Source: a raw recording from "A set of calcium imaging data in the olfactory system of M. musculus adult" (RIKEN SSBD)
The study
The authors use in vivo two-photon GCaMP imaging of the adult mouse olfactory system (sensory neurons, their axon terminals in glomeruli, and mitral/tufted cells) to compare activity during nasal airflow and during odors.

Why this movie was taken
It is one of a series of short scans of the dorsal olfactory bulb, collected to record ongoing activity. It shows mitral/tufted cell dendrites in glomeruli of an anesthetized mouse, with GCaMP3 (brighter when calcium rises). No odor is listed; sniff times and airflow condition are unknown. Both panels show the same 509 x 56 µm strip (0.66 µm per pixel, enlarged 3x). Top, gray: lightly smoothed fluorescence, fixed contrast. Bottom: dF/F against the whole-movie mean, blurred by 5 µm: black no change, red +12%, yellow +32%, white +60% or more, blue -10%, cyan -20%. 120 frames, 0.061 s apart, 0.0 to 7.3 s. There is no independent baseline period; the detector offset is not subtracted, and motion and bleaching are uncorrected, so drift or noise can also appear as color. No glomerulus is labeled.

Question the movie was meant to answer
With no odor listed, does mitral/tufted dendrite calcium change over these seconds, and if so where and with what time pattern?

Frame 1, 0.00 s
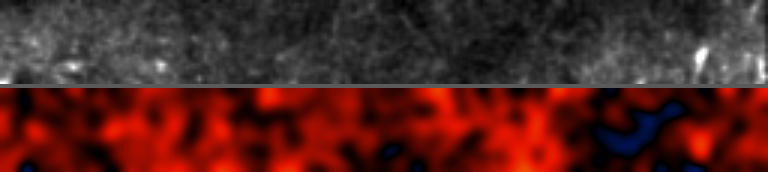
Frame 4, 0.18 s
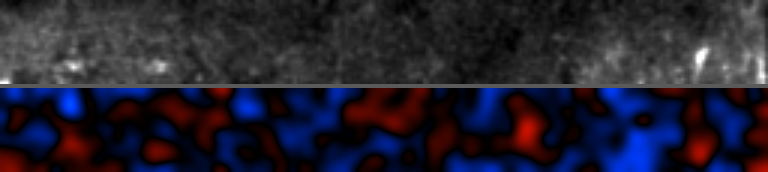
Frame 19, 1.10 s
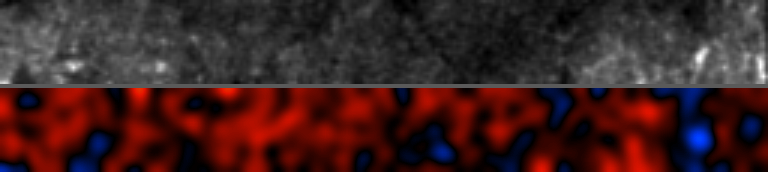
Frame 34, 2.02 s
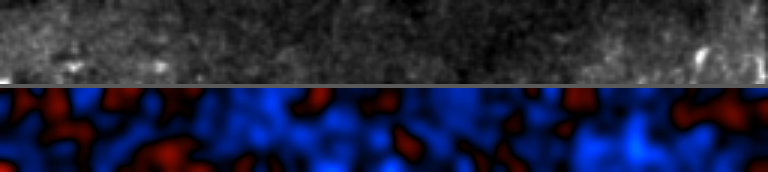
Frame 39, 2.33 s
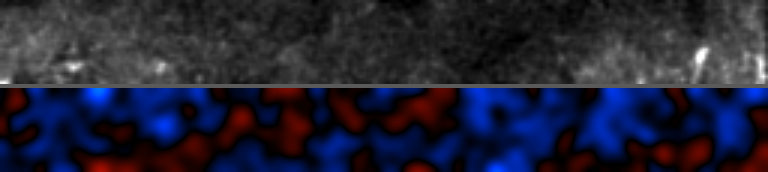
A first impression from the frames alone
Neighbouring dendritic territories share a 2.8 Hz no-odor rhythm but keep different fixed phases and sharp borders. Seen: with no odor listed, the far end leads, the flanking stretch follows by about 50 ms and the middle by about 90 ms. The far-end border returns at the same tissue position (2.09 and 6.44 s, with the middle taking over by 2.27 and 6.56 s). The order does not follow distance along the bulb, so a travelling wave or a common light change fits poorly. Established: sniff-locked activity without odor is known, with different phases in different cells, and sensory neurons respond to airflow. Inference: each territory is one or a few glomeruli with its own airflow latency or inhibition. What merits a second look is that a quarter-cycle phase code may exist without odor, on a map locked to anatomy.

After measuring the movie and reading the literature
Neighbouring bulb territories oscillate at fixed different phases
With no odor listed, three neighbouring stretches in one 7-second recording of a mouse olfactory bulb brighten and dim about 2.8 times per second, each with its own steady delay, which is most likely the already published breathing-driven, glomerulus-specific rhythm.

What could not be tested comes first: there is no respiration trace, airflow manipulation, calcium-insensitive channel or second scan of this field, so cause and long-term stability are inferred.

Mitral and tufted cells collect input in glomeruli, and breathing moves air over the sensory neurons that feed them. The first reader saw neighbouring stretches of one strip pulsing together in rate but not in timing.

The observation holds in this strip. Fluorescence oscillates at 2.76 Hz over about 0-375 um and hardly beyond. Relative to the far end (A), the middle (B) is 97 ms later and the stretch beside the patch (C) 46 ms later, each in 18 of 18 cycles. One shared phase with the measured noise gives at most 7 ms. Only one of two borders is sharp: A/B steps at 125 um, 8 um from the brightness step, while B/C is graded over about 40 um. C is itself uneven, 63 ms above and 36 ms below. 'Leads' is ambiguous by one cycle.

Could processing have made it? The raw strip is displayed with light smoothing, and colors use the whole-movie mean. Both panels, region centres and half strips keep the B lag at 95-99 ms, and no compression-block pattern appears. Blur limits border width, so the fitted 2.6 um is not a true width. Row phases fit a true 2.8 Hz signal rather than an alias, though A's advance is smaller than expected.

Some measurements went the other way. The apparent sideways shift is coherent with the rhythm, here and in the siblings, and the image-match score in C follows it. The shift is 0.1 um or less and predicts 0.05% against 4-10%; B, which oscillates by 8%, shows no such match signal. Axial motion and blood volume remain uncontrolled.

Two of two other strips show the rhythm, with 6 of 6 region pairs outside the common-phase null. Strong territories there differ by only 11-35 ms, so the quarter-cycle offset between strong territories occurs in 1 of 3 strips.

Breathing-driven, glomerulus-specific activity is the best explanation (about 0.88). That the rhythm is breathing and the territories are glomeruli is inference; airflow latency, inhibition, cell type and indicator kinetics cannot be separated.

It is not new. The record names no paper, but it very probably belongs to Iwata et al. 2017, which I could not open; PMC12506969 describes its result as glomerulus-specific mitral/tufted oscillation with airflow-invariant phase. The nearest paper I opened, PMC7378796, reports no-odor breathing locking with diverse phases. A 'code' goes beyond this movie.

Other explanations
1. Motion, focus or common light change, about 0.05. For: apparent x shift is coherent with the rhythm, 0.70 here and 0.87 and 0.89 in the siblings, y 0.57-0.69 in the siblings; image-match score in C peaks at 2.72 Hz, 18x median. Against: x shift is 0.08-0.10 um SD and 0.1 um predicts at most 0.05% against 4-10%; the changing brightness could itself pull both measures, and C is the dimmest region, where match rises with signal (inference); image-match peak is 1.2x in B, which oscillates by 8%, and 2.4-3.3x in bright 395-509 um; one rigid motion gives in-phase or antiphase changes, not 46 and 97 ms. Axial motion was not measured directly.
2. Aliased heartbeat, about 0.01: row phase does not fit.
3. Travelling wave, about 0.02. For: gradients at B/C and within C (63 versus 36 ms). Against: order A, C, B is not monotonic and A/B is a step.
4. Blood-volume modulation, about 0.04: step border and several delays argue against; no control channel, so open.
5. Same drive with different indicator or cell kinetics, or mixing of in- and out-of-focus neuropil: compatible with the main explanation; may set lag size and the graded border; untested.
6. Inhibited rather than delayed territory: cannot tell without inhalation times.

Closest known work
Nearest opened: PMC7378796 (Ackels et al. 2020, passages read): no-odor sniff locking in anesthetized mice in sensory-terminal glomeruli and in 67.5% of tufted and 17.8% of mitral cells, with different preferred phases; differs in GCaMP6f, M/T cell bodies and recorded respiration.
Nearest in content, not opened: Iwata et al. 2017, Neuron (no PMC id found), described in PMC12506969 (passages read): glomerulus-specific M/T phase under airflow; it has airflow control, this movie does not.
PMC3610170 (passages read): respiration-locked M/T fluorescence, mostly bulb-wide averages.
PMC6597857 (passages read): clean-air inhalation responses and suppression in a minority of M/T cells.
PMC13116878 (passages read): stable glomerulus-specific basal activity dependent on airflow; amplitude, not phase.
Left as possibly new: only the fine shape of the A/B border in one strip.

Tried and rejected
Aliasing (row-phase test, a check: poor fit). Lateral motion as sufficient cause (too small). Noise-made lags (outside the null). Compression blocks (no pattern). Display or averaging effect (both panels, inner regions, half strips, a check: B lag 95-99 ms; C lag varies 36-63 ms). Duplicates, saturation, drift. Travelling wave. Lags beyond 380 um (R 0.49 and 0.08, unusable). Focus: image-match test inconclusive in C. Source paper: unavailable.

